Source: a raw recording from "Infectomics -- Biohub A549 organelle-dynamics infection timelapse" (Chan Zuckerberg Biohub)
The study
Live A549 human lung adenocarcinoma cells are filmed in 3D over time on Mantis, a combined label-free and light-sheet microscope, to follow organelles during infection. With this marker there are 45 dengue fields (five wells) and 9 uninfected control fields (one well).

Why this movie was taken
It is one field of that collection, not chosen for what it shows, so it may be uneventful. Dengue virus was given at MOI 5. Left panel: fluorescence, green = TOMM20 (mitochondria), magenta = pAL40 (viral infection reporter). From general knowledge, not the record, such sensors are anchored in the endoplasmic reticulum and move into the nucleus once the viral protease cuts them. Right panel: label-free phase of the same field, one plane. 67 frames, 30 min apart, from 4 h to 37 h after infection (taking the archive's 'hours post perturbation' as the first frame); 0.227 µm per pixel. The fluorescence is a projection that may miss part of the cells' depth, shown at gamma 0.7 with fixed contrast; the brightest parts can saturate. Bleaching, drift and focus are not corrected. Fields of one well can overlap.

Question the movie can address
Do the reporter's location, the mitochondria and cell shape change over time after dengue virus is added, and do cells differ?

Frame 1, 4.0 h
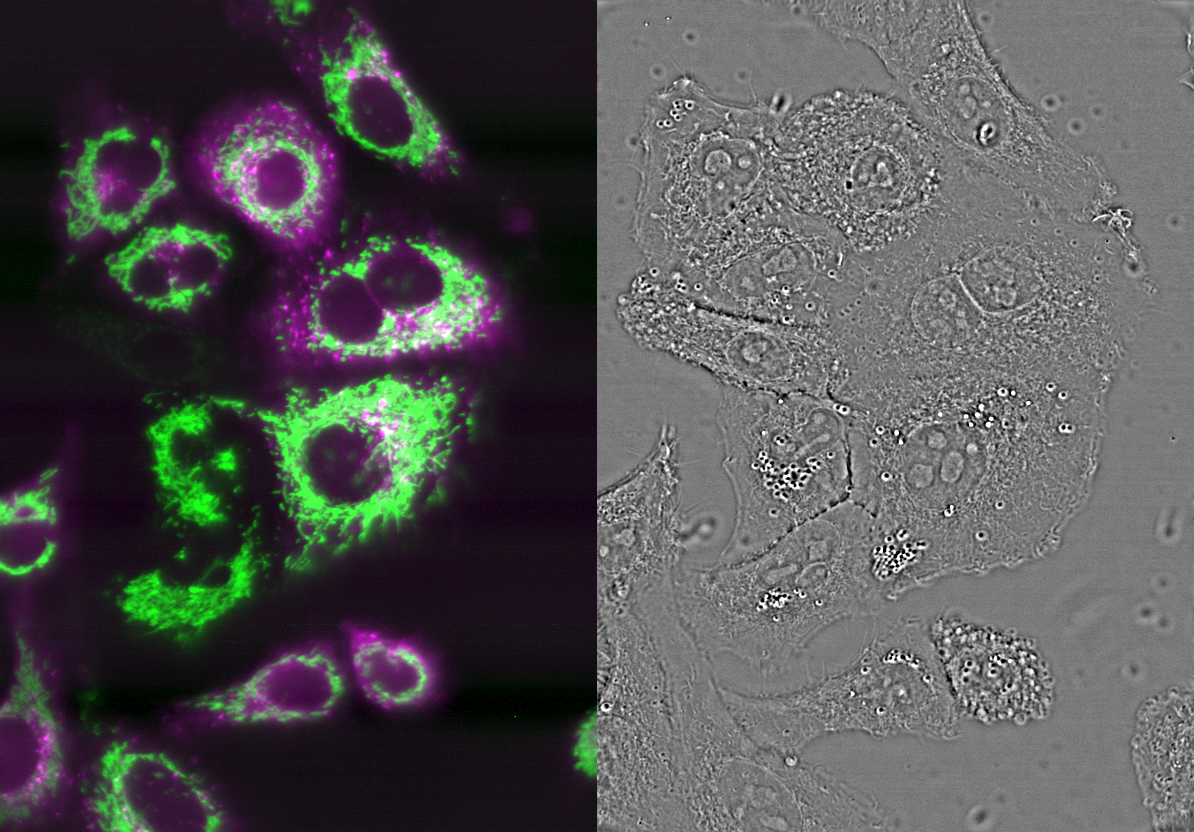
These A549 lung epithelial cells are still in the early stage of a possible dengue infection, with their organelles apparently intact. Dengue enters by endocytosis, and its RNA is translated at the endoplasmic reticulum, where the viral NS2B-NS3 protease cuts the polyprotein and replication compartments form. If pAL40 works like typical sensors of this kind, an uncut reporter stays on the ER and cleavage releases it into the nucleus, so nuclear gain would report protease activity, not viral entry.

At 4 h, most expressing cells hold pAL40 in the cytoplasm, as haze and perinuclear puncta, while their nuclei are dimmer. The faint nuclear signal, clearest in the rounded upper cell, may be out-of-focus cytoplasm in the projection, so it is not yet evidence of cleavage. TOMM20, on the mitochondrial outer membrane, outlines threads and short rods packed around the nuclei, a network normally remodelled by fusion and fission.

The cells already differ: two neighbours carry TOMM20 with little reporter, one is nearly unlabelled, and one appears binucleate. These cells can't all report infection equally. Phase shows mostly flat, spread cells with clear nucleoli and some clustered refractile vesicles or droplets; one small, granular cell is more compact, perhaps stressed, though infection need not be the cause.

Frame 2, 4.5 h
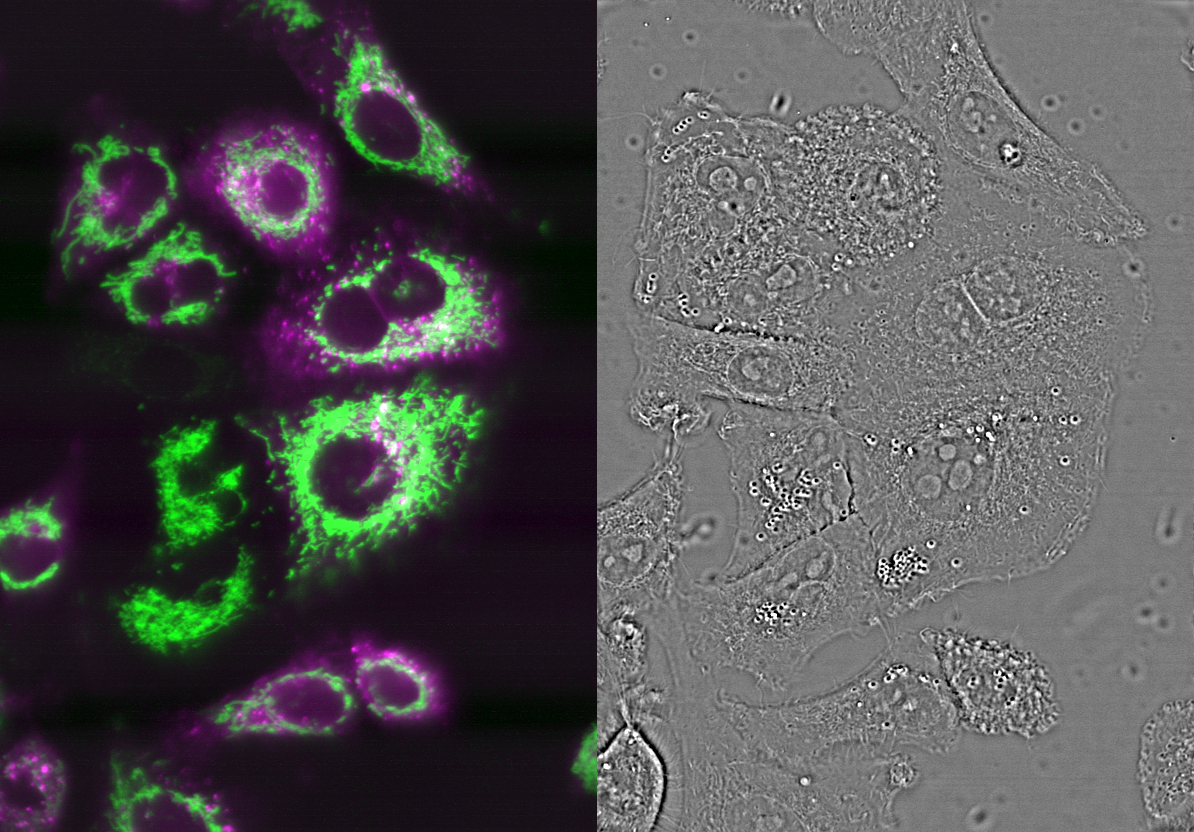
The cells are moving and rearranging their mitochondria, but pAL40 has not clearly moved into any nucleus, so there is still no sign of viral protease cleavage. The reporter stays mostly in the cytoplasm as haze and puncta, with the same weak nuclear haze as before.

In the lower-left corner, an elongated cell has lost its long process and appears rounded and sharply outlined in phase, while its TOMM20 looks diffuse and its pAL40 more punctate. This could be mitotic entry, loss of adhesion or stress; no chromosomes are visible to decide. The elongated upper cell instead pushes its tip outward, and the nearly unlabelled cell spreads flatter.

In the upper reporter-poor cell, an isolated mitochondrial cluster now adjoins a thin TOMM20 curve, while nearby threads shift position. That suggests ordinary transport along the cytoskeleton, perhaps with fusion, though half-hour sampling cannot show the joining. No population-wide fragmentation is evident.

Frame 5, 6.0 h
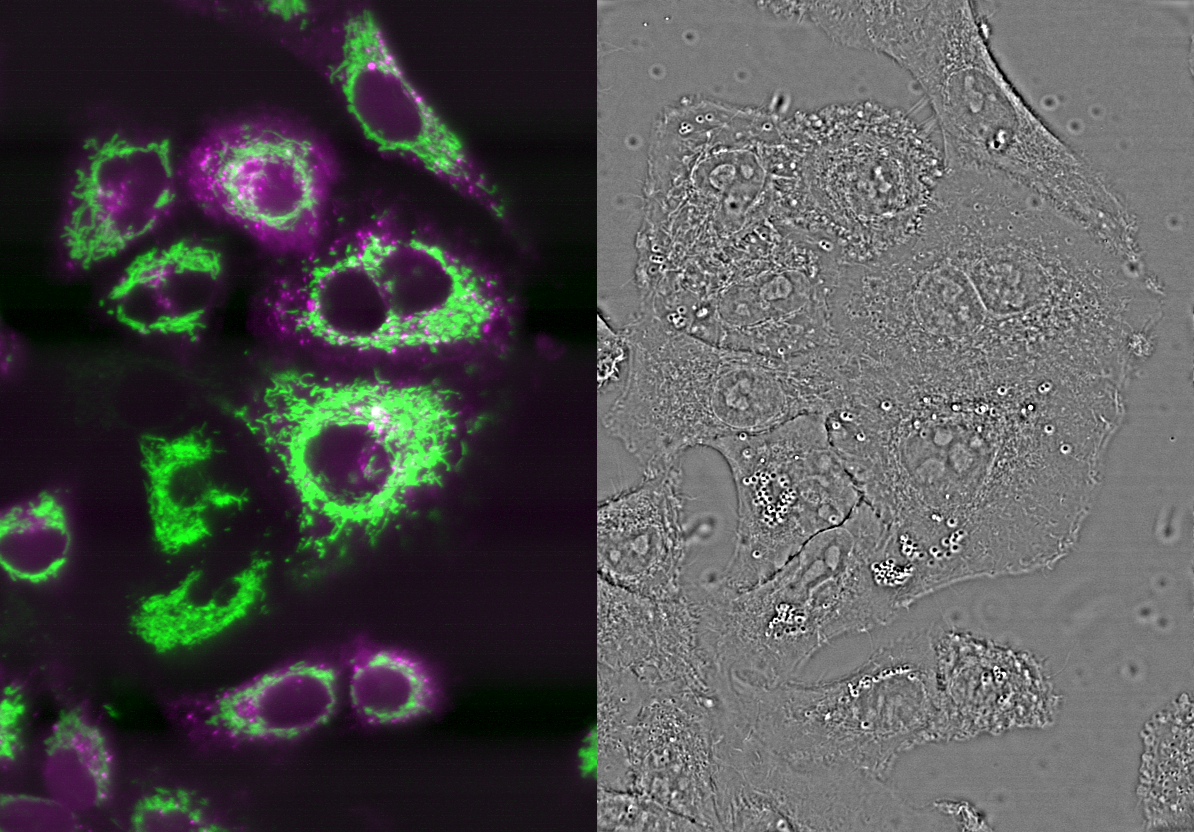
The rounded cell in the lower-left corner has most likely divided, so adhesion loss leading to death now looks unlikely. Sharply rounded on retraction fibres at 4.5 h, it is replaced by 5.0 h by two smaller, sharply outlined cells lying against each other, each with pAL40 puncta clustered on the side facing its partner, as expected of daughters just after cytokinesis. Both flatten over the next hour, though the lower one is cut by the frame edge and no chromosomes were seen. The upper daughter's nucleus is bounded by a fairly even pAL40 haze. In uninfected fields of this experiment daughters re-form nuclei that stay dim, so this may be early cleavage; overlying cytoplasm in a still-thick cell could add to it, so I would not yet call it infection.

The other cells keep cytoplasmic pAL40 around dimmer nuclei, without a clear nuclear shift. In the rounded upper cell, reporter gathers more tightly beside the nucleus, perhaps as ER or other membranes rearrange.

TOMM20 threads persist while their arrangement changes: mitochondria over one nucleus of the apparently binucleate cell have largely cleared, and the reporter-poor cells reshape their clusters. This favours transport and cell movement over widespread fragmentation. The nearly unlabelled cell keeps spreading.

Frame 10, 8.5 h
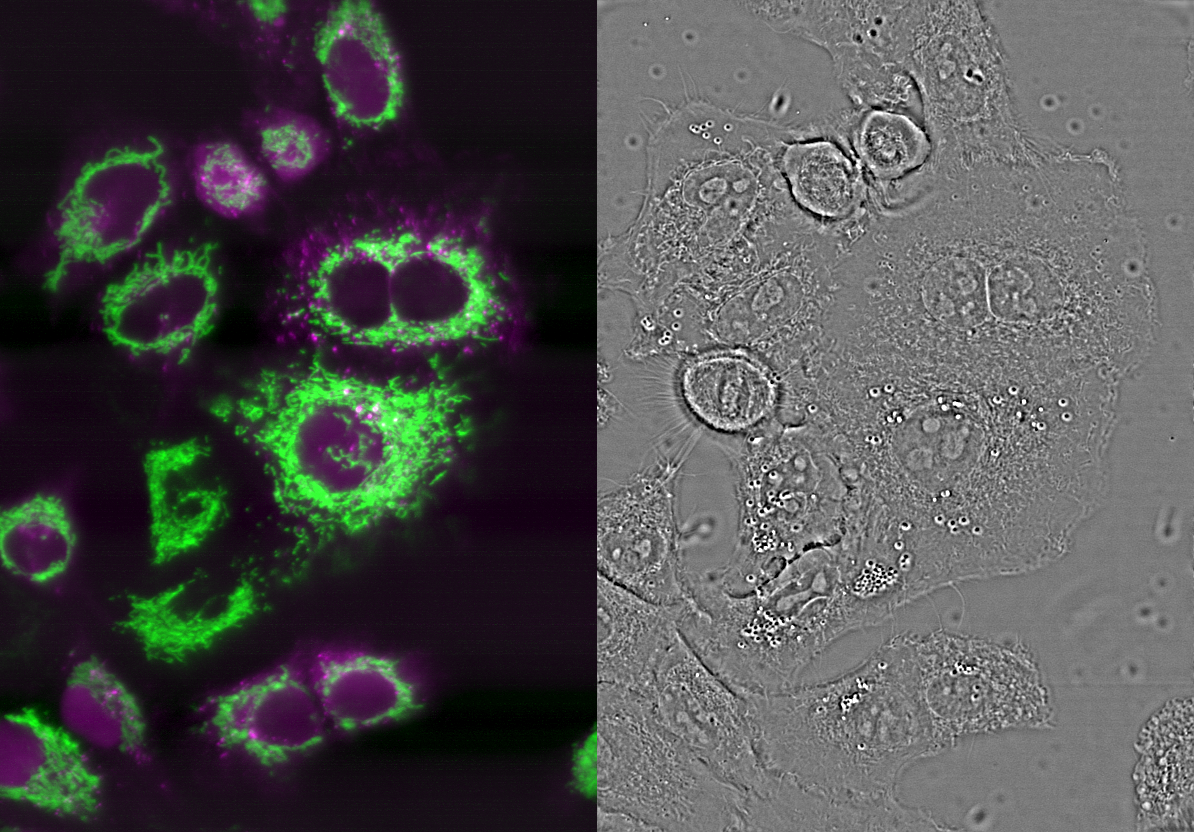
The cell cycle is still running after virus addition: the reporter-rich upper cell has divided. It had pulled in its margin and become compact by 8.0 h, when its nucleus no longer stood out from TOMM20 and pAL40, fitting nuclear envelope breakdown. Half an hour later two small rounded daughters each hold mitochondria and reporter, so the diffuse pAL40 there cannot be read as protease cleavage. The nearly unlabelled cell rounds abruptly at 8.5 h, trailing retraction fibres; the bar-like material inside is probably condensed chromosomes. These events make mitosis still more plausible for the earlier lower-left cell.

The elongated upper cell withdraws its tail, drawing its mitochondria into a ring around the nucleus, probably through adhesion release and contraction.

Nuclear pAL40 is beginning to rise in some interphase cells: in the central and elongated cells it is a third to a half higher than at 6.0 h, and two lower-left cells, one newly in view, have evenly filled nuclei by 8.0 to 8.5 h. The lower pair has barely changed, the left-edge cell not at all, and the binucleate cell's nuclei stay dark. This could be early cleavage, although rounding in the elongated cell could mimic it. TOMM20 networks remain threadlike in the interphase cells.

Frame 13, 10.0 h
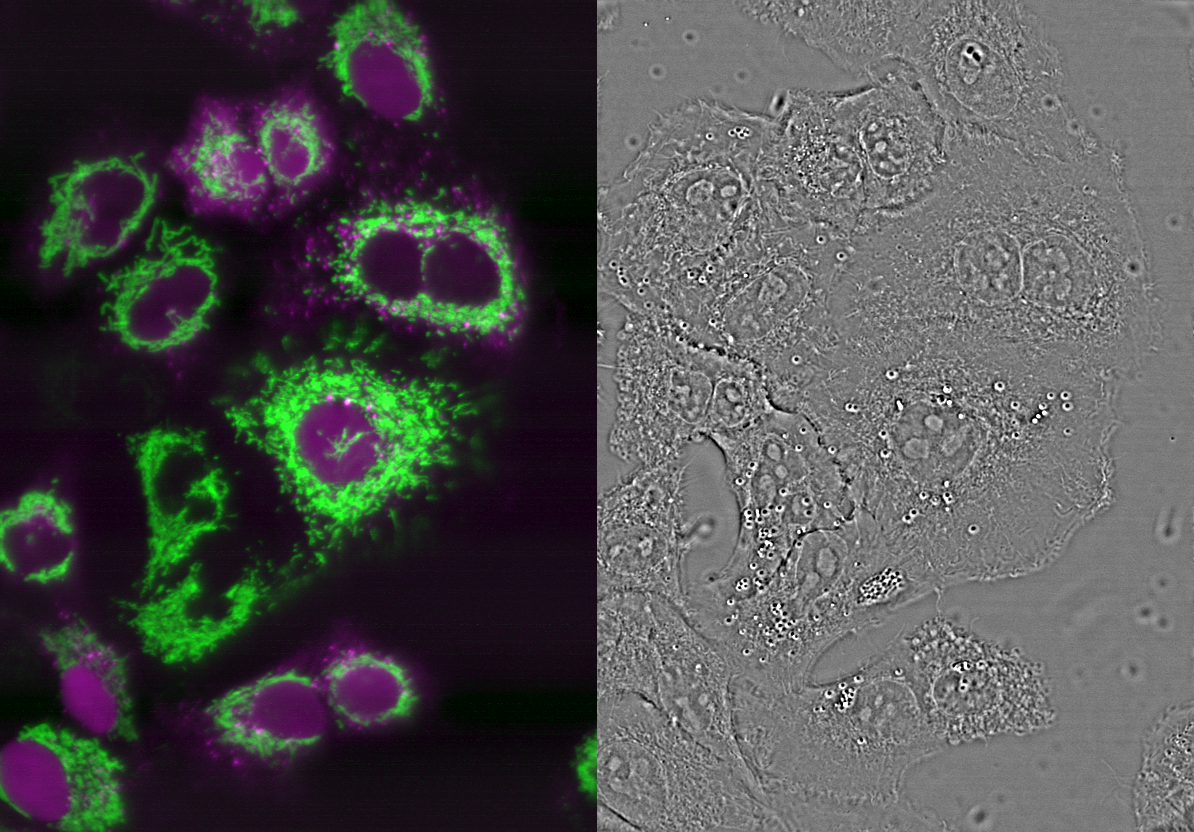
Several infected-dish cells now probably have active viral protease, because pAL40 is accumulating in their nuclei. In the two lower-left cells, the elongated upper cell and the large central cell, reporter fills sharply bounded nuclei more strongly at each step, and the lower pair follows more weakly. The central cell barely changes shape, so thickness or rounding does not explain its gain well. Cleavage at the ER, followed by nuclear import, fits best. Slow leakage is unlikely: uninfected cells filmed in the same experiment keep nuclear reporter at only about half the cytoplasmic level. In other work a dengue sensor of this design also starts entering nuclei at about 8 h after infection, and not in mock-infected cells [PMC9640912].

The response is uneven: the binucleate cell keeps pAL40 in cytoplasmic puncta around dark nuclei, so it is probably uninfected, lagging or a poor sensor.

The nearly unlabelled cell has completed division, with two nuclei side by side by 9.5 h, confirming mitosis. The earlier daughters flatten and reform nuclei; reporter inside them remains ambiguous after envelope breakdown.

TOMM20 threads and rods persist even where nuclear reporter rises, so protease activity has not yet brought obvious mitochondrial collapse.

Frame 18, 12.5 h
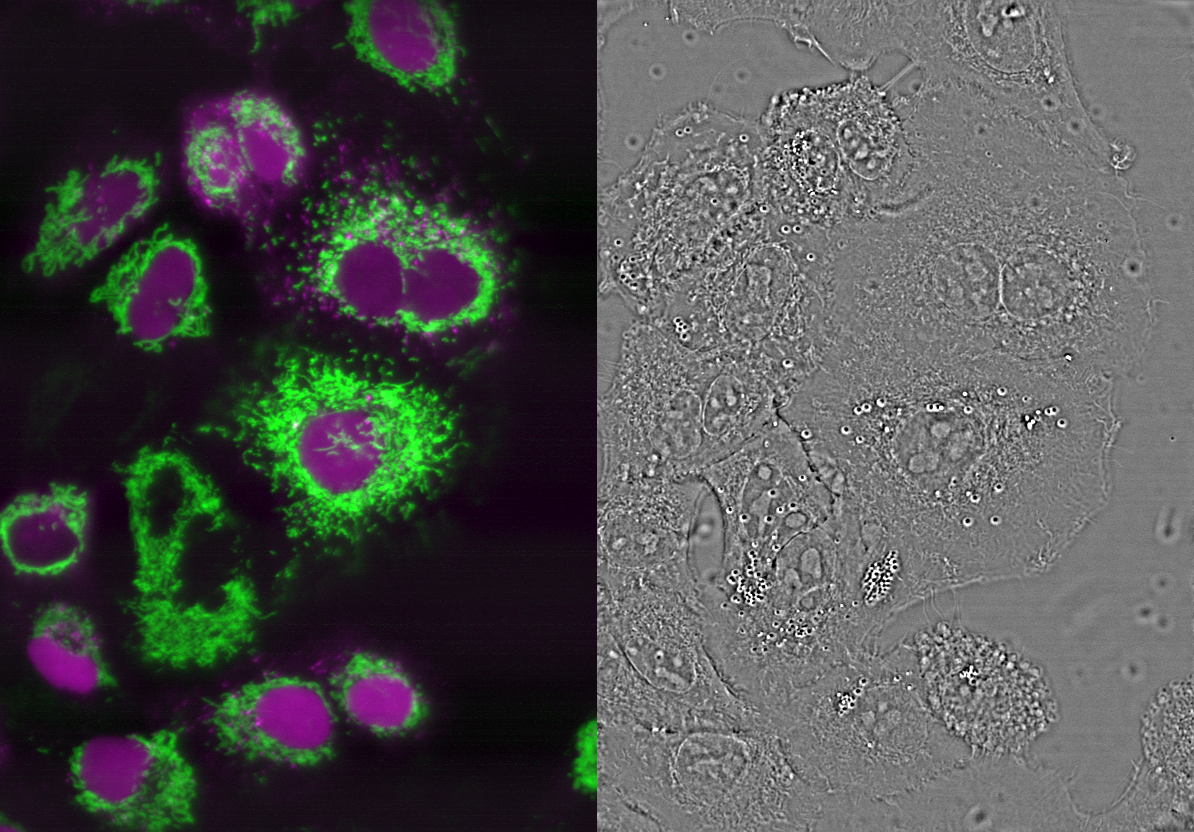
The viral protease is probably now active in more cells, and in early responders cleaved pAL40 keeps accumulating. Reporter rises steadily in the nuclei of the lower pair while their cytoplasmic haze and puncta fade, as expected if an ER pool is cut and imported. The binucleate cell, dark at 10 h, now looks like a slow responder: both nuclei begin to fill from about 11 h and hold nearly three times as much reporter by 12.5 h, as its cytoplasmic puncta thin. The second of the upper-left cells gains too, whereas the left-edge cell stays dim. Uninfected cells of the same experiment show no such filling, which argues against slow leakage.

The right-hand cell of the lower pair contracts and becomes granular, yet its nucleus stays sharply bounded by reporter, arguing against mitosis and suggesting stress or weakened adhesion. The upper daughters also draw together, becoming coarse and trailing retraction fibres, while reporter concentrates in at least one nucleus.

The binucleate cell's mitochondria loosen from a tight ring into scattered rods and dots, perhaps through transport or fission. Threads elsewhere persist, so there is no general mitochondrial collapse.

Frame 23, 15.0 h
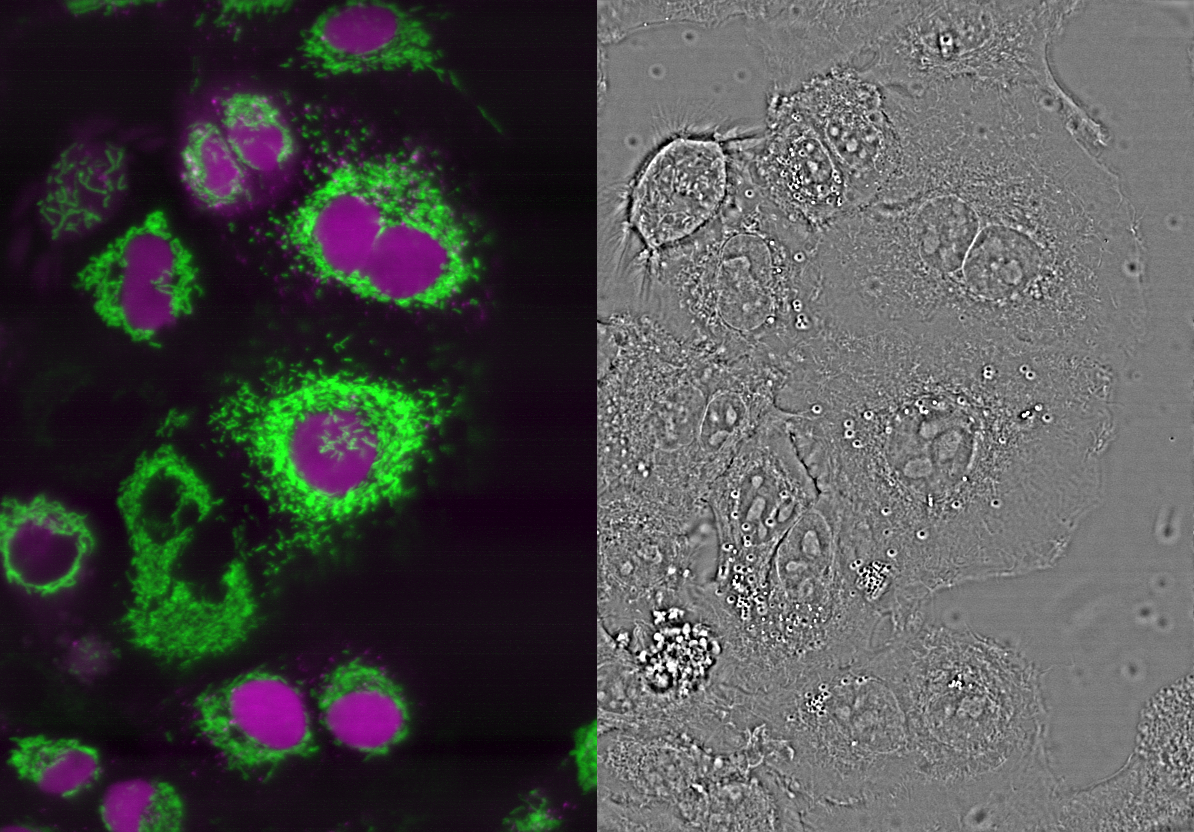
Cells with the same sign of viral protease activity are now meeting different fates. Of the two lower-left early responders, the upper one dies abruptly: flat at 13.0 h, it is shrunken and blebbed by 13.5 h, having lost nearly all TOMM20 while pAL40 lingers in a condensed nucleus, and even that is mostly gone by 14.0 h. This resembles apoptosis followed by membrane leakage; infection is a plausible but unproven cause.

Its neighbour rounds up at 14.5 h and by 15.0 h is replaced by two small cells, so high nuclear reporter does not block division. Their nuclei have already refilled, as expected if cleaved pAL40 is re-imported. The other upper-left cell rounds on retraction fibres and loses its nuclear reporter, probably entering mitosis.

The binucleate cell continues its slow response, its nuclei brightening as cytoplasmic puncta fade. The right-hand cell of the lower pair respreads, so its earlier contraction was reversible. TOMM20 threads and rods persist in surviving interphase cells, and the reporter-poor cells still cannot reveal infection.

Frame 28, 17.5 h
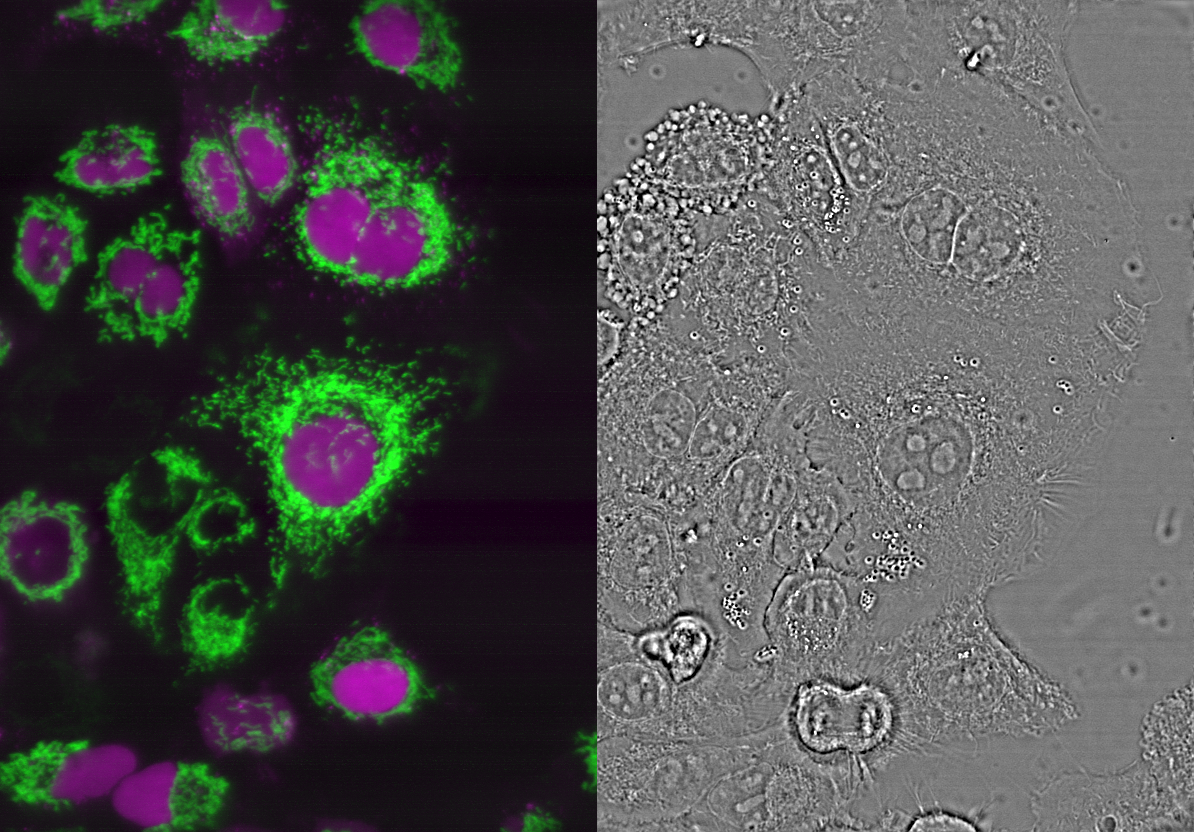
Infected-dish cells keep cycling despite probable viral protease activity, and mitosis now explains the main losses of nuclear pAL40. The rounded upper-left cell did divide: two daughters are present by 15.5 h, and reporter fills their nuclei as they reform, as expected if already cleaved pAL40 is re-imported. Their margins still bleb at 17.5 h, perhaps from prolonged cortical contraction or stress, but their nuclei and TOMM20 threads look intact, so this isn't clear apoptosis.

The left-hand cell of the lower pair repeats the sequence. Its nuclear reporter dims as cytoplasmic haze appears at 17.0 h, suggesting nuclear envelope breakdown; by 17.5 h it is pinched, with two separated chromosome plates, and pAL40 is spread through it.

One reporter-poor cell rounds at 16.5 h and splits by 17.0 h, its daughters apparently receiving unequal mitochondrial shares. The central and binucleate cells hold their nuclear reporter and mitochondrial networks, while the left-edge cell remains dim.

